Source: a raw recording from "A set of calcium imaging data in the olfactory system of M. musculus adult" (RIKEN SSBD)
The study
In vivo two-photon GCaMP imaging in the adult mouse olfactory system (sensory neurons, their axon terminals in glomeruli, mitral/tufted cells), comparing activity during nasal airflow and during odors at several dilutions.

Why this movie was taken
It is one trial of a series pairing valeraldehyde or benzaldehyde (1:100) with periodic or continuous airflow; it was not chosen for its content and may be uneventful. This trial is valeraldehyde 1:100 with periodic airflow, one artificial sniff per 0.6 s (odor, dilution and airflow inferred from labels, the sniff period also from the series' signals). The signal is thought to come from mitral/tufted cell dendrites in glomeruli (inferred); GCaMP variant not recorded. Both panels show the same 509 x 24 µm strip, 0.66 µm per pixel. Top: fluorescence (gray, fixed contrast, lightly smoothed). Bottom: dF/F against the mean of 47-52 s, 4 µm blur: black no change, red +30%, yellow +80%, white +150% or more, blue -25%, cyan -50%. 207 frames, 0.106 s apart, each the mean of 3 scans, cover 47.0-68.8 s of a 76 s recording. Odor onset is not recorded; about 54 s is inferred from other sampled trials' signals. No motion or bleaching correction; detector offset not subtracted.

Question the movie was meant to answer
Does fluorescence along the strip change with the sniff cycle or around odor delivery, and if so where, when and in which direction?

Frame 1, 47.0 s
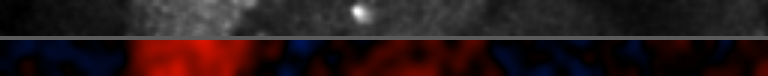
The strip crosses the glomerular layer of a mouse olfactory bulb, where the axons of sensory neurons sharing one odorant receptor converge on a glomerulus and release glutamate onto mitral and tufted cell dendrites. The GCaMP signal, thought to lie in those dendrites, reports calcium entering as they are depolarized, while local interneurons restrain the input and output. Earlier studies found airflow responses in sensory axons of about half of glomeruli (reviewed in PMC13116878), so glomeruli can follow the sniff rhythm without odor. Here an artificial sniff is drawn every 0.6 s, and valeraldehyde will probably arrive near 54 s; the test is which glomeruli follow airflow and how odor alters their activity.

At this moment, before the inferred onset, one region is already active: dendrites in a patch about 80 µm wide, the size of a glomerulus, hold calcium nearly 20% above their own 47–52 s mean. This is probably the high phase of an airflow-driven cycle, though one frame cannot exclude spontaneous activity or drift. The neighbouring neuropil stays near its mean, with a weaker rise of about 6% beside a compact bright spot, perhaps a juxtaglomerular cell body. Its brightness alone shows high resting fluorescence, not activity.

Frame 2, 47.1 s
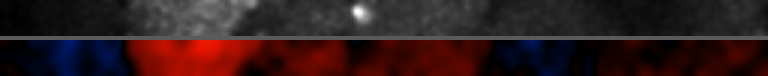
Dendrites in the active glomerulus-sized patch are still about 20% above their mean, a little more than a tenth of a second ago, so this glomerulus was caught near its peak rather than in decline. The neuropil between it and the compact bright spot, at its mean a tenth of a second ago, is now weakly above it. Together with the region beyond the spot, it forms a broad low rise of 8–9%.

Near-simultaneous gains in adjacent territories would fit a shared drive, probably airflow exciting sensory neurons of several receptor types, with the strong patch receiving more or better-synchronized input. The weak rise could instead be out-of-focus light from the bright glomerulus, a small tissue shift or frame-to-frame noise. The tissue on the far side of the active patch stays slightly below its mean, which argues against a uniform brightening of the whole strip. Whether these gains fall and return every 0.6 s will decide.

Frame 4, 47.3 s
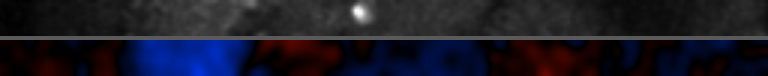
The active glomerulus is emptying: calcium in its dendrites fell from about 20% above the mean to near it within about 0.1 s, then to roughly 15% below by 47.3 s. The simplest reading is that sensory drive waned between sniffs and the dendrites cleared their calcium, perhaps helped by local inhibition. The low phase need not mean suppression below rest, because the reference mean includes the peaks. The patch dims in place while the compact spot stays put, which argues against a sideways tissue shift, though not movement in depth.

The neuropil beyond the spot falls alongside, on a much smaller scale, from about 8% above its mean to 4% below. The strip between the two behaves differently: it keeps its small rise for a further frame and is still slightly above its mean, so it does not simply mirror out-of-focus light from the strong patch. The flanking tissue on both sides drifts upward by a few percent as the glomerulus empties, possibly a different sniff phase. A rise again near 47.7 s would support sniff locking.

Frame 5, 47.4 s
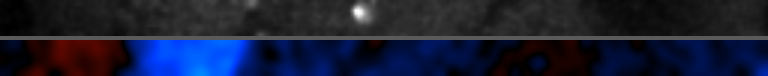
The active glomerulus reaches a deeper trough, its dendrites now about a third below their mean. Calcium has dropped by a nearly constant 17–18 percentage points in each of the three steps since the peak. Simple clearance after an abrupt end to input should slow as calcium runs down, so this steady fall suggests instead that sensory drive tapers off, or that inhibition builds, while pumps and exchangers empty the dendrites. The dimming keeps its sharp border, as expected if the drive belongs to one glomerulus.

The neuropil between this glomerulus and the compact spot has lost its small rise and sits about 6% below its mean, as does the tissue beyond the spot. The strip in between seems to follow the same cycle weakly and about 0.1 s later. The flank on the opposite side is now about 7% above its mean while its neighbour is low, so light spilling from the glomerulus cannot explain it; a different sniff phase is likely but needs another cycle.

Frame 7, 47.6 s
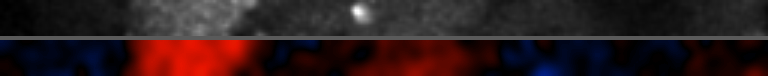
The glomerulus has been driven again: calcium in its dendrites climbed from about a third below the mean at 47.4 s to slightly below it at 47.5 s, then to about 23% above. This return to the 47.1 s level after about half a second fits the 0.6 s sniff, though one cycle cannot prove locking. Recovery took two frames against three for the fall, as expected if a synchronized sensory volley depolarizes the dendrites quickly while drive and calcium then fade more slowly. The whole patch refills within its former border, again pointing to shared input to one glomerulus.

The neuropil beyond the compact spot rises in step with it, but only to about 8% above its mean. The strip between glomerulus and spot trails again: it was still about 5% below its mean at 47.5 s and has only just reached it, which supports a slight lag. The opposite flank, 3–7% above its mean at 47.4–47.5 s, has slipped just below it. Its repeated opposition strengthens the case for a different sniff phase or local inhibition.

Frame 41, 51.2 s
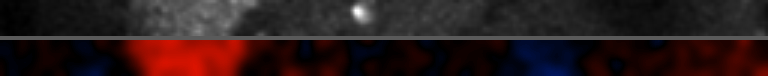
The main glomerulus is still following the artificial sniff, with no sign of a new state before the inferred odor onset. Its dendrites fell from about 20% above the mean at 50.6–50.7 s to about a third below at 51.0 s, then recovered to 22% above by 51.2 s. Since 47 s every cycle has peaked 19–25% above the mean and bottomed out 30–34% below, on a steady 0.6 s period, so phase-locked airflow drive is now much more likely than spontaneous activity. The fast refill and slower fall also recur, and such steady swings suggest little adaptation of this input.

Neighbouring neuropil again lags: between the glomerulus and the compact spot it stays raised at 50.8 s and low at 51.1 s. The opposite flank again runs against the glomerulus, 3–5% low at 50.7–50.8 s and 7–8% raised at 51.0–51.1 s. This repetition favours weak, differently timed sensory input or local inhibition. Sideways tissue movement is an unlikely cause, because the compact spot hardly shifts with the sniff; movement in depth remains possible.

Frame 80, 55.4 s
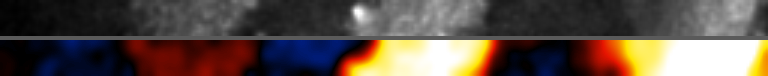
Odor has probably arrived, at about 54.6 s: two glomeruli that had been near their mean are strongly driven, one beside the compact spot and one at the far end of the strip. Within 0.1–0.2 s their dendrites pass 90% and about 150% above the mean, as expected if valeraldehyde activates their sensory neurons' receptors; the near one peaks above 130% at 55.4 s. Both follow the sniff. The near one falls to about 16% at 55.1 s, the far one only to about 115%, so its calcium is not emptied between sniffs. They refill by 55.3 s, while the airflow-driven glomerulus is still in its trough, and the near one begins to fall first too, so their drive comes earlier in the sniff.

That first glomerulus is briefly boosted: the first odor sniff lifts it to 30% at 54.8 s, above its previous 19–25% peaks, and it then empties as before. Valeraldehyde may weakly excite its sensory neurons too. Its neighbour, by contrast, loses its peak at once, never exceeding its mean, and the tissue between the odor glomeruli dips slightly; lateral inhibition could do this. The territory beyond the spot now shows itself to be a distinct glomerulus. The spot itself barely changes, so that putative cell is not visibly recruited.

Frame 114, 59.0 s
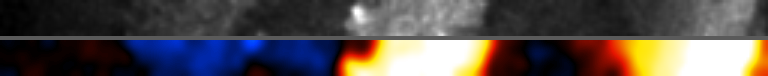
About four seconds into the presumed odor period, the two odor-driven glomeruli keep responding to each sniff while the airflow-driven glomerulus has lost its response step by step. Its peaks shrank over about four sniffs, from 24% above the mean at 55.5 s to 13, 3 and then just below zero by 57.3 s, reaching 4% below at 58.5 s, yet its dendrites still fall to a third below. Because the peaks shrink but the troughs do not, a weaker sensory volley fits better than bleaching. The gradual loss suggests adaptation of its sensory neurons; inhibition by interneurons that the active glomeruli recruit, or odor blocking its receptors, could also contribute.

The near odor glomerulus still swings between about 15% and 140%, showing little adaptation. The far one reaches at least 150% and dips to 70–95%. A small body, the size of a juxtaglomerular cell, also switches on beside the compact spot at the near glomerulus's edge. Its calcium ripples with the sniff but accumulates, its level between pulses climbing from about 4% at 55.8 s to over 40% at 58.7 s, so it integrates the odor pulses. Elsewhere, most odor-responsive juxtaglomerular cells lie within 20 µm of their parent glomerulus (PMC3578271).

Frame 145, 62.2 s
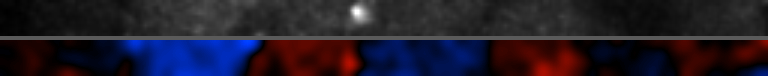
The odor drive has almost certainly ended: the tenth and last large pulse peaks near 60.2 s. Dendrites of the near odor glomerulus are back at their mean by 60.7 s and those of the far one take about a second to follow. The abrupt stop of both fits odor clearance, since little adaptation had appeared before. The near glomerulus then undershoots, to about 14% below its mean at 61.2 s and still 3–12% below at 61.8–62.2 s, which could be after-inhibition, reduced resting input or bleaching. The small cell at its border, whose calcium had kept building up to the end, drains more slowly and is still about 15% above its mean at 62.2 s.

Airflow alone still paces the tissue. The first glomerulus falls about 35% below its mean at 61.8 s and refills by 62.0 s, but only to about its mean. Its peak remains depressed after the odor glomeruli fall quiet, apart from a single 5% rise at 60.9 s. That weakens inhibition relayed from them as the cause; lasting inhibition, sensory adaptation or slow drift remain possible.

The neighbouring glomerulus, whose peaks had stayed at or below 4% during odor, now reaches 13% at 61.6 s and 10% at 62.1 s, again peaking late, consistent with release from inhibition. Tissue between the odor glomeruli rises to about 13% during the first glomerulus's trough, suggesting another sniff phase.

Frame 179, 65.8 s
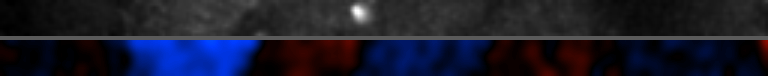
With the odor gone, the bulb keeps following airflow, and the near odor glomerulus beside the compact spot is climbing out of its dip. Its dendrites, below their mean for a whole sniff at 61–62 s, now swing from about 8% below at 65.3 s to 5% above at 65.5–65.6 s, much as before odor. The weak rhythm persisted through the dip, so what recovers is mainly the level it rides on. Bleaching would not reverse, so fading after-inhibition or recovering resting input better explains the earlier dip. The small cell at its border has drained almost to its mean.

The airflow-driven glomerulus still empties to about 35% below its mean at 65.4 s, yet peaks only about 4% above it at 65.6 s. Its peak, which lay 2–5% below the mean from 62 to 64.5 s, is slightly better but well short of the earlier 20–25%, five seconds after the odor glomeruli fell quiet. That favours lasting sensory adaptation, prolonged inhibition or slow drift over inhibition sustained by their activity.

Its neighbour peaks one frame later, about 10% above its mean at 65.7 s, while its opposite flank and the tissue between the odor glomeruli rise during its trough. These sniff-phase differences survive the odor, so they probably reflect differently timed airflow input or local inhibition.

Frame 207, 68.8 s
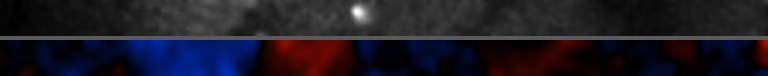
The bulb ends the trial still paced by airflow, and the first glomerulus has settled into a reduced rhythm. Its dendrites empty to about 35% below their mean at 68.4 s, then refill within two frames to about 8% above at 68.6 s. Peaks have held at 4–6% since 65 s, so that last one is within their scatter: recovery from the low of a few percent below the mean is real but small, and has nearly stalled well short of the earlier 20–25%. A partial regain argues against steady bleaching alone, while its slowness fits sensory adaptation or inhibition that outlasts the odor by many seconds.

Its neighbour, about 10% above its mean at 68.7–68.8 s, again peaks later and holds calcium as the first glomerulus declines. The near odor glomerulus keeps its weak rhythm, roughly 5% below to 6% above its mean, so its post-odor dip has passed. The opposite flank and the tissue between the odor glomeruli still rise around the first glomerulus's trough. Airflow thus sets a lasting, glomerulus-specific rhythm, on which valeraldehyde probably imposed strong, transient activation of two glomeruli and slowly reversing depression of another.

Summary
Dendrites of mitral/tufted cells, the likely signal source, receive pulsed sensory input glomerulus by glomerulus. Before odor, airflow alone drove one glomerulus from about 20–25% above its mean to a third below and back every 0.6 s, while a neighbour followed weakly and about 0.1 s later. Matched trials with continuous airflow lack this rhythm, so the airflow pulses cause it. The quick refill and slower, steady fall fit a synchronized volley that tapers off as calcium clears.

Valeraldehyde probably reached the tissue near 54.6 s. Two glomeruli were then driven past 130% and 150%, in ten pulses 0.6 s apart, the last near 60.2 s. The near one returned to its mean within half a second, the far one in about a second. A small cell, probably juxtaglomerular, at the near glomerulus's border accumulated calcium over the whole odor period and drained over several seconds. The airflow-driven glomerulus was boosted by the first odor sniff (30%), then lost its peaks over about four sniffs while keeping its deep troughs, and recovered only to about 4–8% above its mean by the end. The near odor glomerulus dipped after odor, then returned to its earlier level.

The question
Yes. One glomerulus rises and falls with the sniff before odor (47.0 against 47.4 s; again by 51.2 s). From 54.6 to 60.5 s two others rise strongly and pulse with each sniff, then return close to their means by 62.2 s. The airflow-driven glomerulus changes the other way, its peaks shrinking from 56 s and gone by 57.3 s. Weaker rhythms also follow the sniff: one flank and the tissue between the odor glomeruli, about 3–5% in amplitude, rise when the main glomerulus empties. They repeat in a second valeraldehyde trial and vanish under continuous airflow. Because odor timing was not recorded, attribution to valeraldehyde rests on the response itself and its repetition. The bright spot hardly moves with the sniff, so sideways motion matters little; movement in depth and slow drift are less well excluded.

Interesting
1. The airflow-driven glomerulus stayed depressed after the odor glomeruli fell quiet, as it did in a second trial. In a valeraldehyde trial with continuous airflow the same region answers the first odor pulse strongly and later ones weakly. Its sensory neurons may therefore detect valeraldehyde and adapt, losing airflow sensitivity as well. Elsewhere, glomerular habituation after 30 s of odor was traced to the sensory neurons (PMC4585128). I am sure of the smaller peaks, moderately of adaptation; lasting inhibition is the rival. Imaging sensory terminals alongside dendrites, with local inhibition blocked and blank-air trials, would separate them.

2. Glomeruli have different sniff phases: the airflow glomerulus's neighbour peaks later, while the near odor glomerulus, in step with the airflow one before odor, runs about 0.07 s ahead of it during odor. This may reflect receptor sensitivity, airflow route or inhibition. Faster imaging with recorded pressure, varied sniff period and dilution would test it.

3. Two odor glomeruli with only a weak airflow rhythm pulse strongly for six seconds with little decline, while the cell at the border integrates the pulses. Odor and airflow sensitivity may thus be partly separate. The far glomerulus reaches the top of the displayed range, which could hide decline there; the near one does not. Cell-type labels and shorter odor pulses would show what the slow cell is and what its build-up does.

